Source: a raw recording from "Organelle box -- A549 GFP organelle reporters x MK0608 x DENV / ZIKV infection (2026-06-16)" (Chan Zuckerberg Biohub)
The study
Live A549 human lung adenocarcinoma cells, each well carrying one GFP organelle marker and one mCherry virus reporter, are filmed with or without dengue (DENV) or Zika virus, and with the replication inhibitor MK-0608 or its solvent DMSO. The collection allows organelles and reporter to be compared across these conditions.

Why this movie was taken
It is one of 16 fields of well C2, dengue virus with DMSO. Fields may overlap and are not independent replicates; nobody chose this one for what it shows. Top left: GFP-TOMM20 (mitochondrial outer membrane), maximum projection that may not span the whole cell depth. Top right: label-free phase, one plane. Bottom left: mCherry pAL40, a DENV infection sensor; from general knowledge, not the record, such sensors are anchored in the endoplasmic reticulum and enter the nucleus once cut by the viral protease. Bottom right: merge, GFP green, mCherry magenta. Spinning-disk confocal, 0.353 µm per pixel, fluorescence reduced in size, fixed contrast, gamma 0.7; bright parts can saturate. Four frames at 0, 6, 12 and 18 h after the first; filming began a few hours after virus addition, dose not given. Cells can move, divide or detach unseen between frames. No bleaching, drift or focus correction.

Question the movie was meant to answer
Do the distribution of the DENV sensor and the arrangement of mitochondria change over 18 h in virus-exposed, vehicle-treated cells, and if so when and in which cells?

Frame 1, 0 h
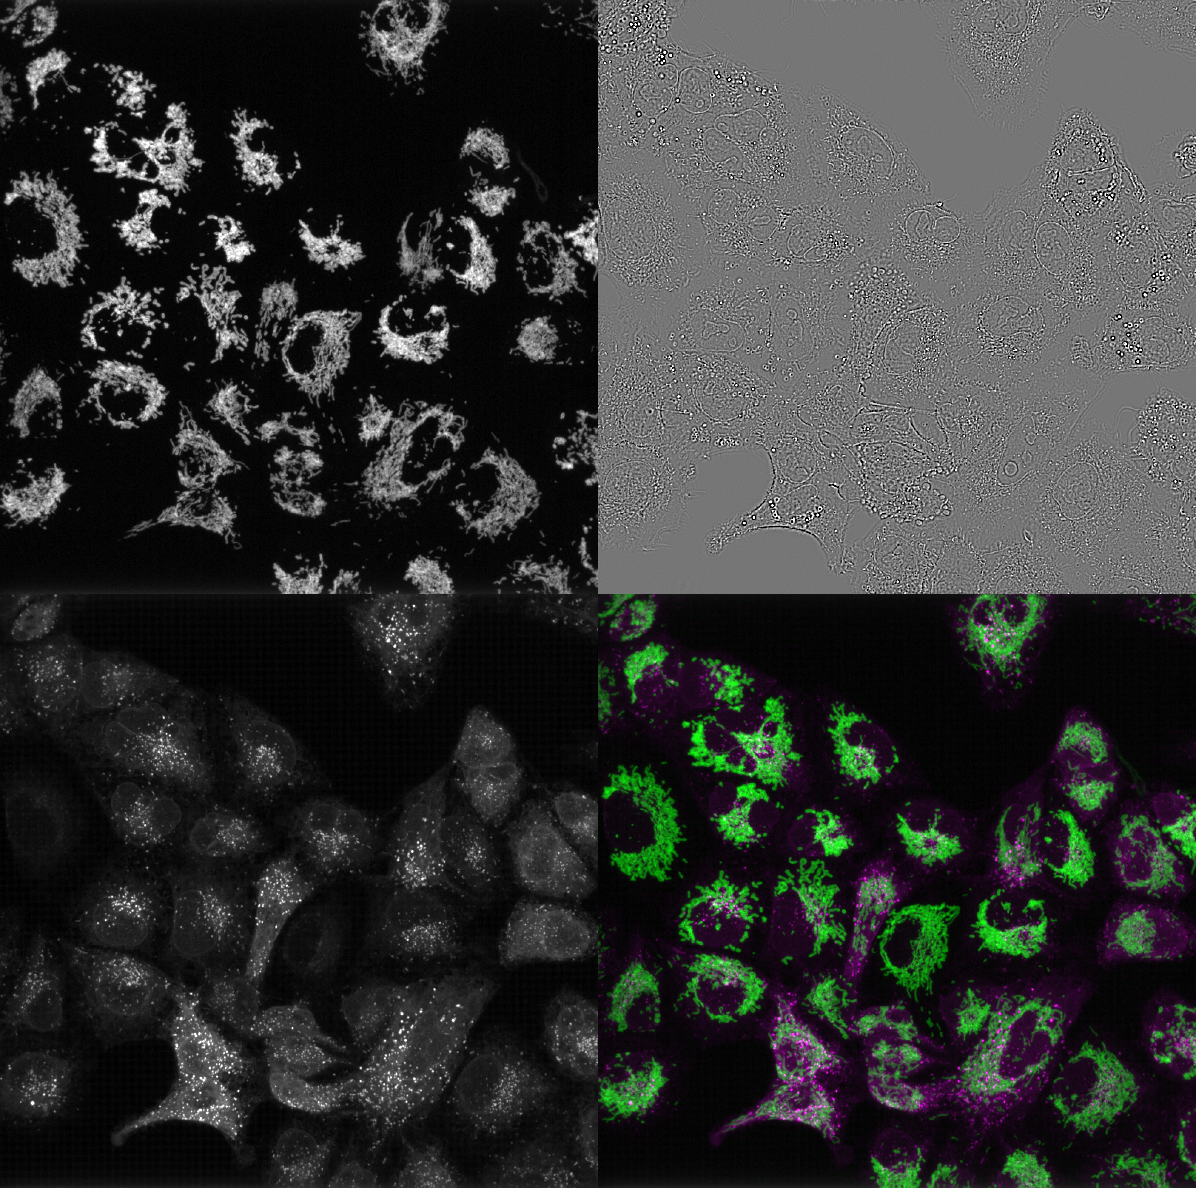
These A549 cells, an epithelial line from human lung, keep a mitochondrial network that constantly fuses, divides and travels along microtubules, in close contact with the endoplasmic reticulum. Dengue virus uses that same ER: in other work, its RNA is translated there into a polyprotein, which the viral NS2B-NS3 protease helps cut, and replication proceeds in remodelled ER membranes. If pAL40 works like a published ER-anchored sensor, protease activity should free mCherry to enter the nucleus (PMC9640912). DMSO should leave replication unblocked. Dengue has been reported both to elongate mitochondria (PMC6288372) and, through its protease in A549 cells, to shorten them (PMC4696832), so either direction is possible.

The cells are mostly spread and attached, in a patchy sheet with open gaps. TOMM20 marks dense mitochondria, often gathered on one side of the nucleus or curving around it; some cells have long threads, others shorter, clumped pieces, so shape already varies before any change can be followed. The sensor is a lacy cytoplasmic signal that also rims the nuclei, as expected for intact sensor in ER and nuclear envelope. Its bright perinuclear puncta are possibly lysosomes holding acid-resistant mCherry, or sensor aggregates; uninfected cells carry them too. The rims show that some cells already have two nuclei or lobes. No nucleus clearly outshines its cytoplasm, so protease activity is not evident yet, though early infection would be invisible. Sensor level differs greatly between cells, and a few with well-labelled mitochondria carry almost none, so a switch there would be harder to see.

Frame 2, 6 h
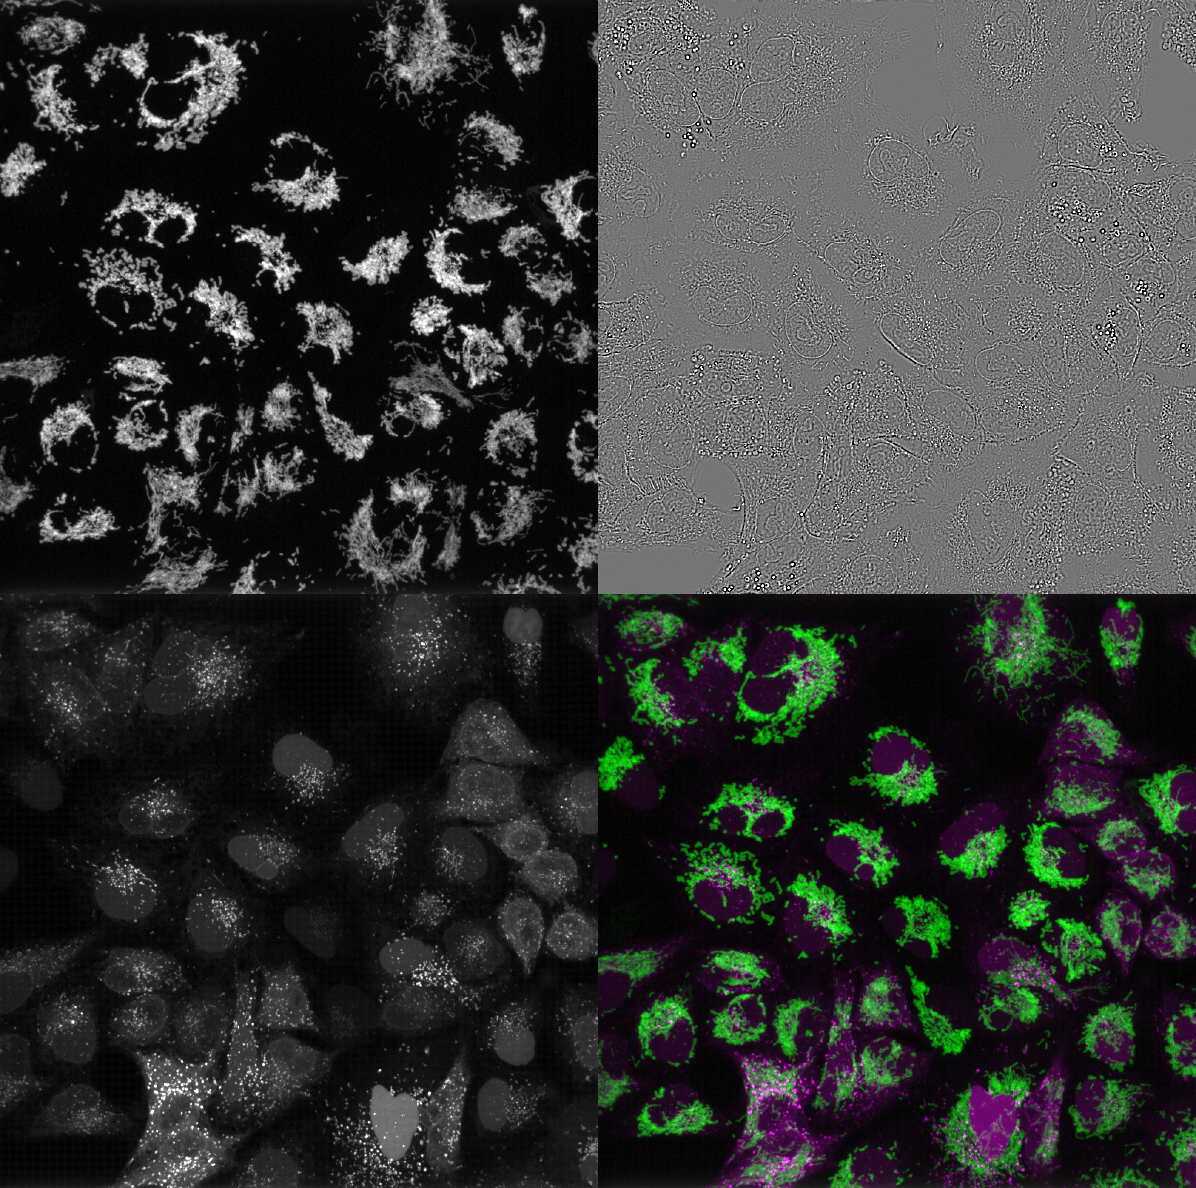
Within these six hours the viral protease has probably become active in many cells: mCherry now fills numerous nuclei above the level of their cytoplasm, which no cell clearly showed at 0 h. About 17 nuclei are at least five times brighter than their surroundings. This fits the sensor being cut from its ER anchor and imported as viral proteins accumulate; in a similar reporter, nuclear signal began about 8 h after dengue infection (PMC9640912). It is most striking in a broad cell with a lobed nucleus, but some low expressers also show faint nuclei, so weak sensor does not always hide infection. The response is uneven. A cluster of small cells and several bright ones keep the sensor mainly cytoplasmic, many with the nuclear rim of intact sensor; they may be uninfected or at an earlier stage. Perinuclear puncta persist, so that pool is not simply emptied by cleavage.

The mitochondria show no matching shift: cells with bright nuclei still have perinuclear networks, from threads to short pieces. Movement makes most cells hard to match. Cleavage by host proteases alone is unlikely, because nuclei do not fill this way in the uninfected fields compared.

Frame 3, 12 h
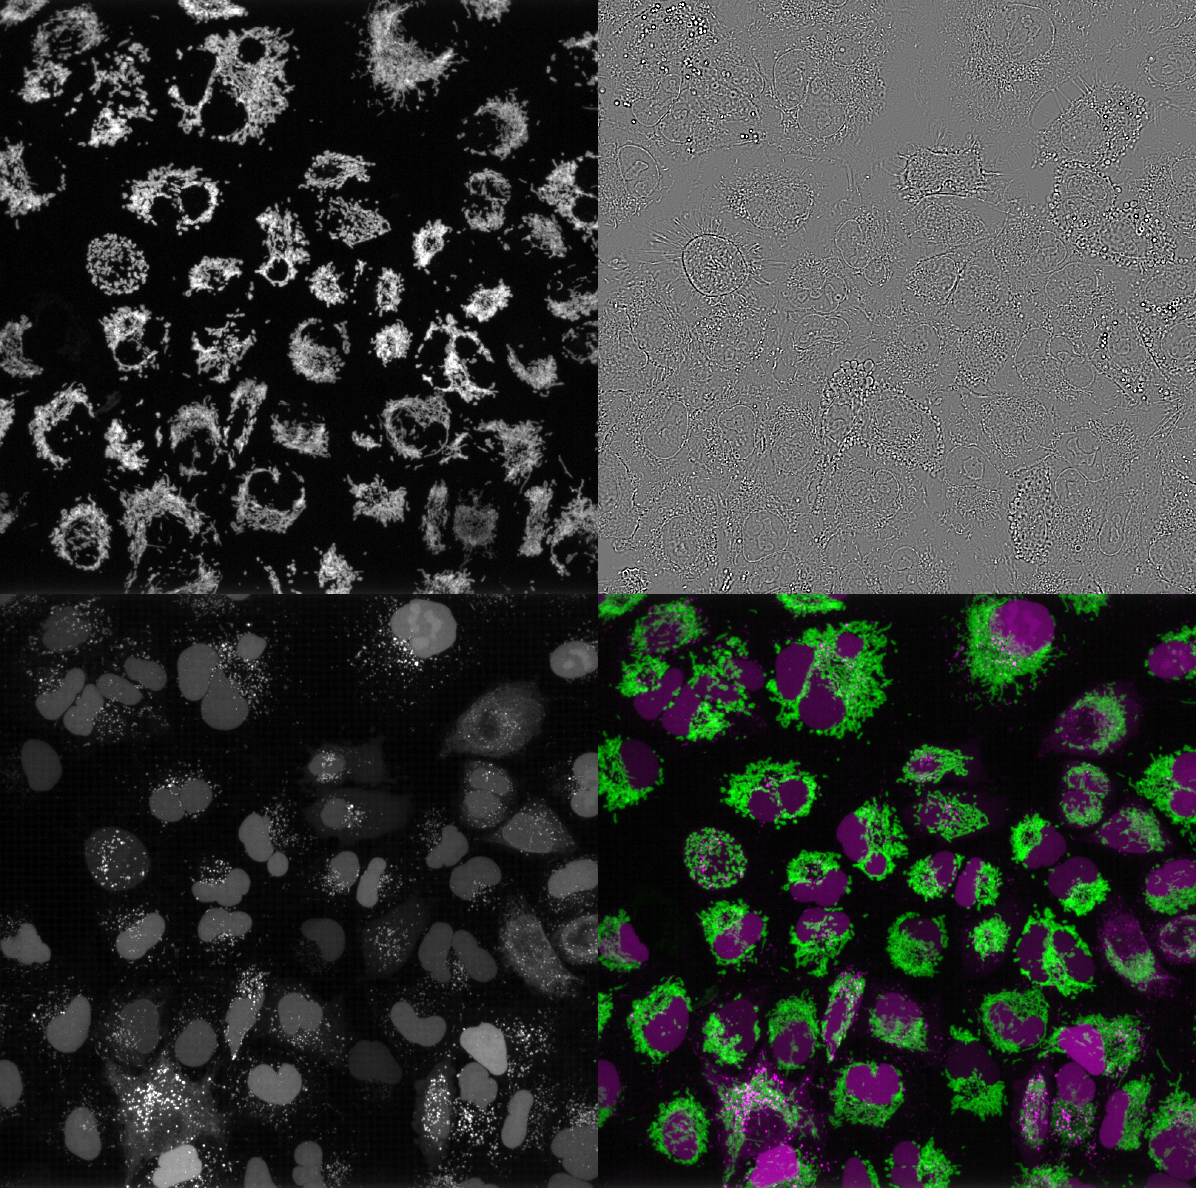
Sensor cleavage has probably spread to most of the field. mCherry now fills the majority of nuclei, many with almost dark cytoplasm: about 37 nuclei are at least five times brighter than their surroundings, against 17 at 6 h. A broad cell at the upper edge, probably the same one, had only a faint nucleus and now has one of the brightest. Holdouts remain: a few right-hand cells, a dim cell with diffuse sensor and a large high expresser. In the high expresser the nucleus is darker than the cytoplasm, so little sensor seems to have been cut, which points to low protease activity rather than simply excess substrate. The elongated cells now have nuclei brighter than their cytoplasm.

Many nuclei look kidney-shaped or paired. Perinuclear replication membranes might indent them, but paired and lobed nuclei were already present at 0 h and occur in uninfected cells, so binucleation or ordinary A549 variation is a strong alternative.

One cell has rounded up with retraction fibres, no visible nuclear outline, scattered short mitochondria and diffuse mCherry, most likely mitosis, in which mitochondria normally fragment and the nuclear envelope opens. Elsewhere two adjacent cells with small filled nuclei also have smooth mCherry throughout the cytoplasm; they have probably just divided and are re-importing reporter already cut.

Elsewhere mitochondria still range from threads to compact clumps beside nuclei, with no uniform remodelling to match the sensor's shift.

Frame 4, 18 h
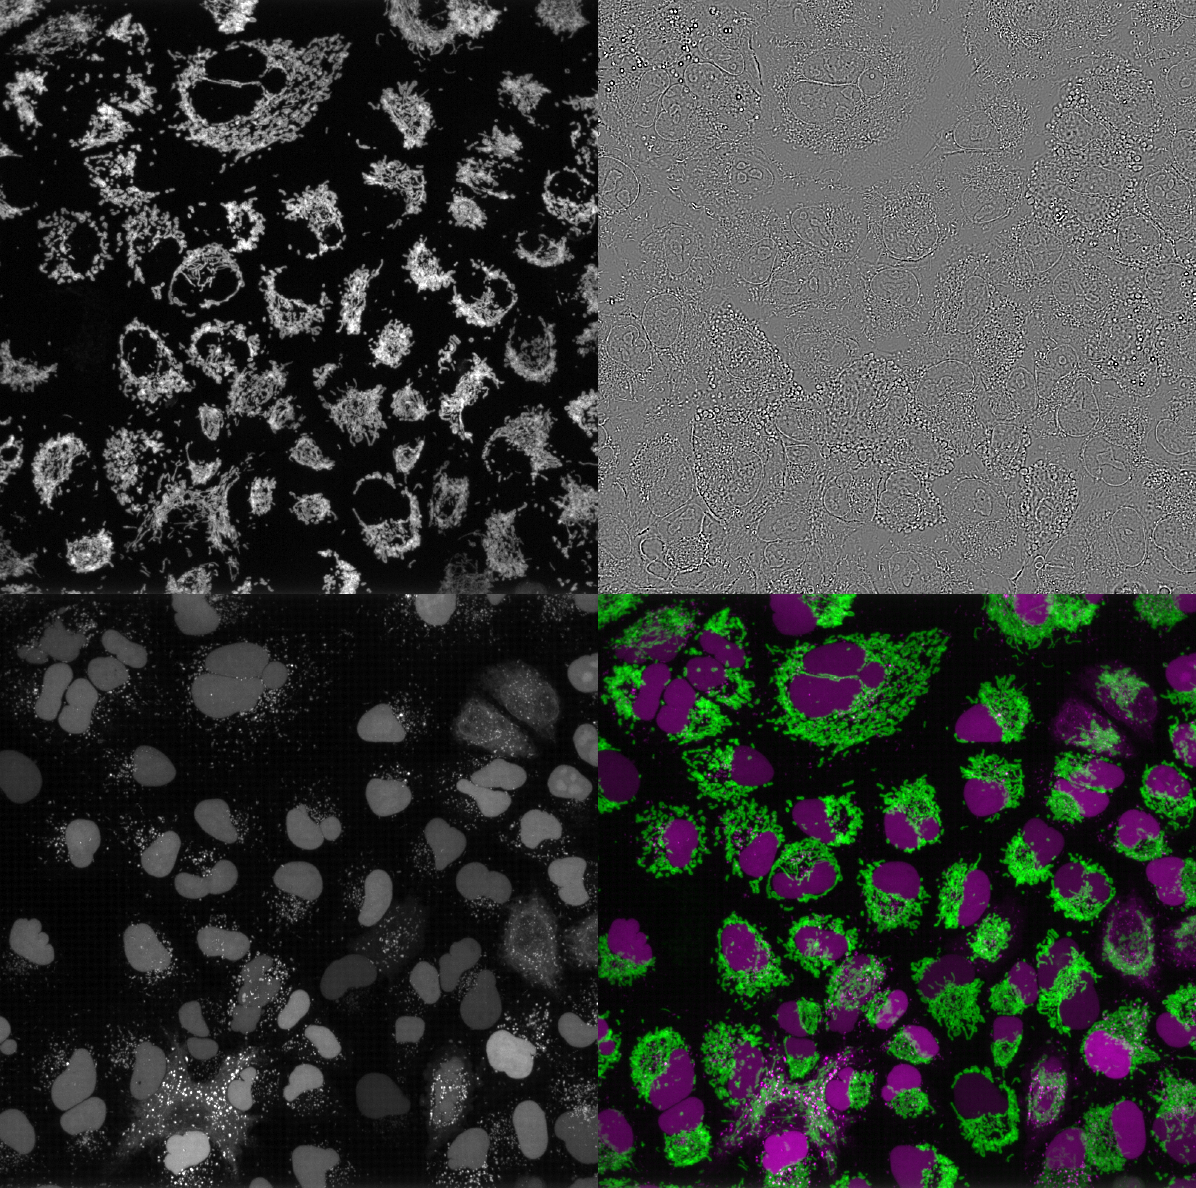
Sensor cleavage is now evident in nearly every cell, with mCherry in the nucleus and dark cytoplasm. Most of the switch came before 12 h; this interval adds stragglers and clears the cytoplasm of several cells that were only partly switched. The main holdouts are an adjacent pair, probably daughters of the cytoplasmic cell seen there at 12 h, other right-hand cells including one at the field edge, a dim cell with diffuse sensor, and the punctate high expresser. Where the pair and right-hand cells keep a nuclear rim of sensor, it is probably still intact in the ER, so low protease activity or no infection explains them better than excess substrate. The elongated cell that looks mottled with puncta has a nucleus about four times brighter than its cytoplasm, so it has switched.

The rounded cell has apparently divided: two neighbours in its place have short, scattered mitochondria and mCherry-filled nuclei, as if soluble reporter was re-imported after mitosis. Division alone could therefore not explain cytoplasmic holdouts.

A large cell near the top has three nuclei or lobes pressed together, with thin mitochondria squeezed between them. Probably the same cell already had mitochondria running between nuclei at 6 h, when its nuclei were only weakly filled, so the arrangement is not a product of this late stage.

Mitochondria remain mixed, threads to short pieces, and cells stay attached. The sensor changed; mitochondria did not change uniformly, and their segment lengths overlap those of uninfected cells. The absence of nuclear filling in the uninfected fields supports dengue as the cause of the sensor change.

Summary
A549 cells carry a sensor, probably ER-anchored, whose mCherry should enter the nucleus once the dengue protease cuts it as viral proteins accumulate at the ER. At 0 h, mCherry lies in a lacy cytoplasmic pattern with nuclear rims and perinuclear puncta, and no nucleus clearly outshines its cytoplasm. By 6 h many nuclei have filled, unevenly between cells. By 12 h most are filled and many cytoplasms are dark; by 18 h only a few cells keep mainly cytoplasmic sensor. This course fits spreading protease activity, though staggered entry, different replication rates and later rounds of infection would look alike. Excess substrate alone is a weak explanation for holdouts: one bright cell already had an intensely filled nucleus at 6 h, while the main high expresser's nucleus stays darker than its cytoplasm.

Mitochondria stay in networks beside or around nuclei, from threads to short pieces. One cell rounds up at 12 h and has apparently divided by 18 h; a second pair had probably just divided at 12 h. The sheet becomes more crowded, through division, migration or both, without obvious widespread death.

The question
Partly answered. The sensor clearly changes distribution: nuclei at least five times brighter than their surroundings number about 1, 17, 37 and 53 at 0, 6, 12 and 18 h. In two uninfected fields the number stays at four or fewer, so the switch is very probably caused by dengue. In one dengue field with MK-0608 it is later, about 1 at 6 h and 8 at 12 h, but 39 by 18 h. If representative, the inhibitor delays cleavage without preventing it. The exceptions at 18 h include an adjacent pair, other right-hand cells, a dim cell and the punctate high expresser. Six-hour gaps prevent exact onset times and make most cells impossible to follow.

No uniform mitochondrial rearrangement accompanies the switch. A coarse measure of mitochondrial segment length shows no trend and overlaps uninfected fields; subtle changes in length or position could escape it. The rounded cell's scattered mitochondria fit mitosis. One or two fields per condition cannot exclude a mitochondrial effect.

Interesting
1. Sensor-positive cells may keep dividing. The cell that rounded at 12 h may be one with a filled nucleus at 6 h, and its two probable daughters are nuclear-positive at 18 h. Another probable new pair at 12 h has small filled nuclei in smoothly filled cytoplasm, as if re-importing cut reporter. Division is likely, prior infection less certain. Filming every 10 minutes, then staining for viral NS3, would test this.

2. One large cell near the top has several nuclei or lobes, with mitochondria between them, probably from 6 h onwards, and paired or lobed nuclei are common elsewhere, including at 0 h and in uninfected fields. Failed cytokinesis, fusion or ordinary A549 variation is therefore likely for many. Added denting by viral membranes remains possible: about 60% of filled nuclear outlines at 18 h were indented in two vehicle-treated dengue fields, against about a third in one MK-0608 field, but touching nuclei may inflate this. A DNA and lamin stain with full z-stacks, compared with mock, would separate these.

3. The total signal in puncta falls by about 40% from 6 to 18 h, although cells become more numerous. It falls similarly in another vehicle-treated dengue field and in the MK-0608 dengue field, but rises or holds steady in two uninfected fields; puncta size does not clearly change. Cleavage diverting mCherry to nuclei, so that less reaches puncta, with lysosomal turnover of the old pool, could explain this. LysoTracker and a cleavage-resistant sensor would help.

